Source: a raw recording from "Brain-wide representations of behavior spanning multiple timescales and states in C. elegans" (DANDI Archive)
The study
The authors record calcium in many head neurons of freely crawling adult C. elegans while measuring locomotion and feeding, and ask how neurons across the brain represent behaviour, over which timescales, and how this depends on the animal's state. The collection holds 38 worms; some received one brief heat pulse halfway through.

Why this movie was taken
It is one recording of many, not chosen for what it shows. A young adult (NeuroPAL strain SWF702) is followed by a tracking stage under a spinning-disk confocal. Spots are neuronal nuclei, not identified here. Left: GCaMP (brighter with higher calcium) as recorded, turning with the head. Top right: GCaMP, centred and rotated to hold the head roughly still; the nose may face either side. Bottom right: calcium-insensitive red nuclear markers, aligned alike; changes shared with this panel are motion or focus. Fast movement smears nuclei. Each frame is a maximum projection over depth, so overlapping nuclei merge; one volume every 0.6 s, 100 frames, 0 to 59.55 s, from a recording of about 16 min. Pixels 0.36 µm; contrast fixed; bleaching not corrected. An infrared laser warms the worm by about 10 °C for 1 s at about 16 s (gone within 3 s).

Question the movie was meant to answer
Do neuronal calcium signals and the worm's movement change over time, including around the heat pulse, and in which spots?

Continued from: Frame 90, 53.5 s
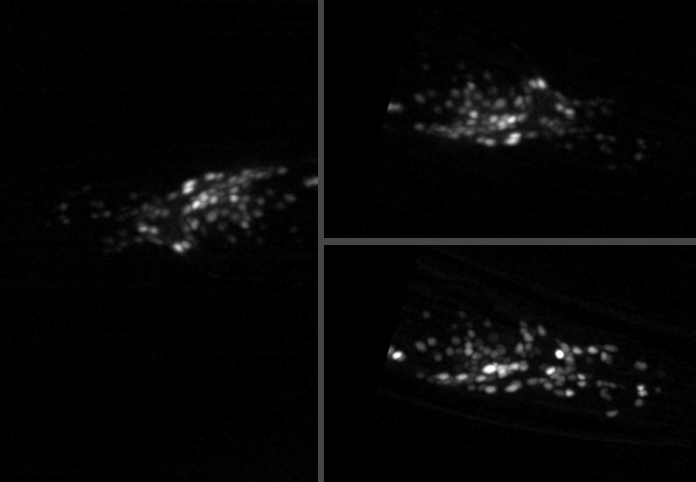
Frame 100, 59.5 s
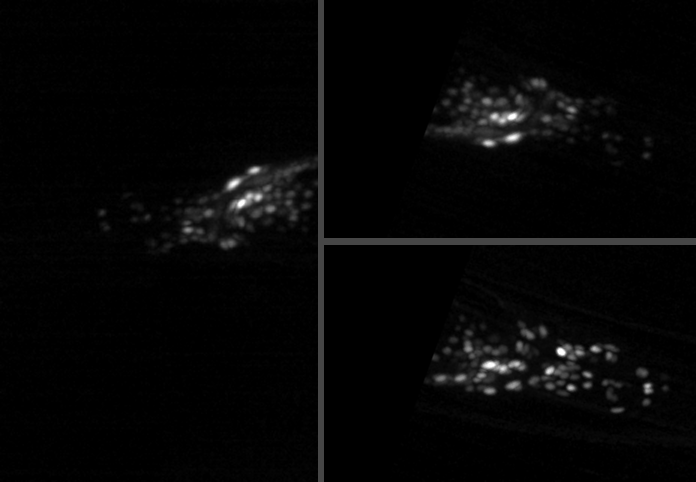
The worm starts another reversal, and its neurons switch again, ending a dorsal-nucleus phase of only about 6 s after a slowing forward run, compared with some 17 s for the one before. The dorsal nucleus beside the nerve ring keeps strong GCaMP to 56.5 s, weakens at 57.1 s and has dimmed by 57.7 s, as the ventral pair and deeper cluster begin to recover; these become intense by 59.5 s. The behaviour record scores backing from 57.8 s to the end, so the dorsal decline comes at or just before it. Red at the dorsal nucleus also falls, but less, and the red nuclei crowd together at 58.3 s, indicating some roll. Calcium therefore probably fell dorsally and rose ventrally.

Posture changes little, but from about 56.5 s the head drifts tailward along its own axis in the field, as expected if the tracker lags behind an animal that has begun to reverse.

The exchange again follows direction of travel: the ventral group is strong when the worm backs, the dorsal nucleus when it does not. Two opposing populations, perhaps linked by mutual inhibition, with irregular dwell times would do this. The movie ends before the new reversal's outcome, and lasting heat effects remain unproven.

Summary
The worm's head ganglia house neurons that set crawling, reversal and turning; calcium enters them on depolarisation, and nuclear GCaMP reports this with a short lag. By the behaviour record the unstimulated worm backed up until 9.6 s, bending roughly every 5 s, then made a tight turn with its own body beside its head near 10–12.6 s and crawled forward. A ventral pair and a deeper cluster were strongest during the reversal and faded after the turn, while a dorsal nucleus beside the nerve ring brightened more than twofold by 16.2 s. Around the heat pulse the worm began backing (16.9–20.5 s); the dorsal nucleus fell and the ventral group strengthened again. The pattern then flipped as the worm ran forward and paused (about 21–40 s), flipped back in a reversal (40.9–48.1 s), returned in a forward run after a ventral turn (by about 51 s), and reversed once more as backing resumed at 57.8 s. Two populations with opposing activity, one tied to reversal and one to its absence, explain this.

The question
Largely answered for movement and calcium, partly for heat. The clearest spots are the ventral pair, the deeper cluster and the dorsal nucleus. Dorsal GCaMP relative to red was about 0.4–0.7 in well-resolved reversals and above 1 in established forward movement or pause; the ventral region changed the opposite way, from about 0.8 at its strongest to 0.35–0.4. Exchanges came near 13, 17, 21–24, 41–43, 50–53 and 57–58 s. The brief scored reversal at 11.4–12.6 s is unreliable because of a tracking jump. The heat pulse was followed within about a second by a reversal, and all three other heated worms examined also began reversing at 16.2–16.9 s, so an evoked escape is likely; two unheated worms reversed spontaneously at about 15 s, so timing in one animal is no proof. GCaMP relative to red fell briefly at 16–17 s in every heated worm and in neither unheated one, even where nuclei were sharp, so this is probably sensor warming. Later exchanges occurred without heat. Display ceiling, roll and overlap limit single-nucleus claims.

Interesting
1. The dorsal nucleus and ventral group exchange activity with direction of travel, the dorsal one staying high for about 6 to 17 s, through runs and a pause. Mutual inhibition or shared upstream control could do this. The exchange is fairly certain, the mechanism unknown. RID, whose soma is in the anterior dorsal ganglion, and which is active in forward movement (PMC5120884), or RME, which opposes AVA (PMC13661047), are candidates only. Identify the cells with NeuroPAL colours, then silence each group and see whether the other rises.

2. At about 49–51 s, during the ventral turn that ended a reversal, the dorsal nucleus rose before the ventral group had dimmed far. Turning circuits might help end the reversal state. Confidence is low to moderate, with one clear event, some roll and a clipped display. Align neuron-tracked traces to turns across the full recording, and inhibit RIV or SMDV during reversals.

3. In the first reversal the ventral group stayed strong, and probably climbed, while dorsal and ventral bends alternated. It may encode the reversal state, perhaps its duration or vigour, more than each bend. Confidence is moderate. Correlate red-normalised, unclipped traces with velocity and curvature.

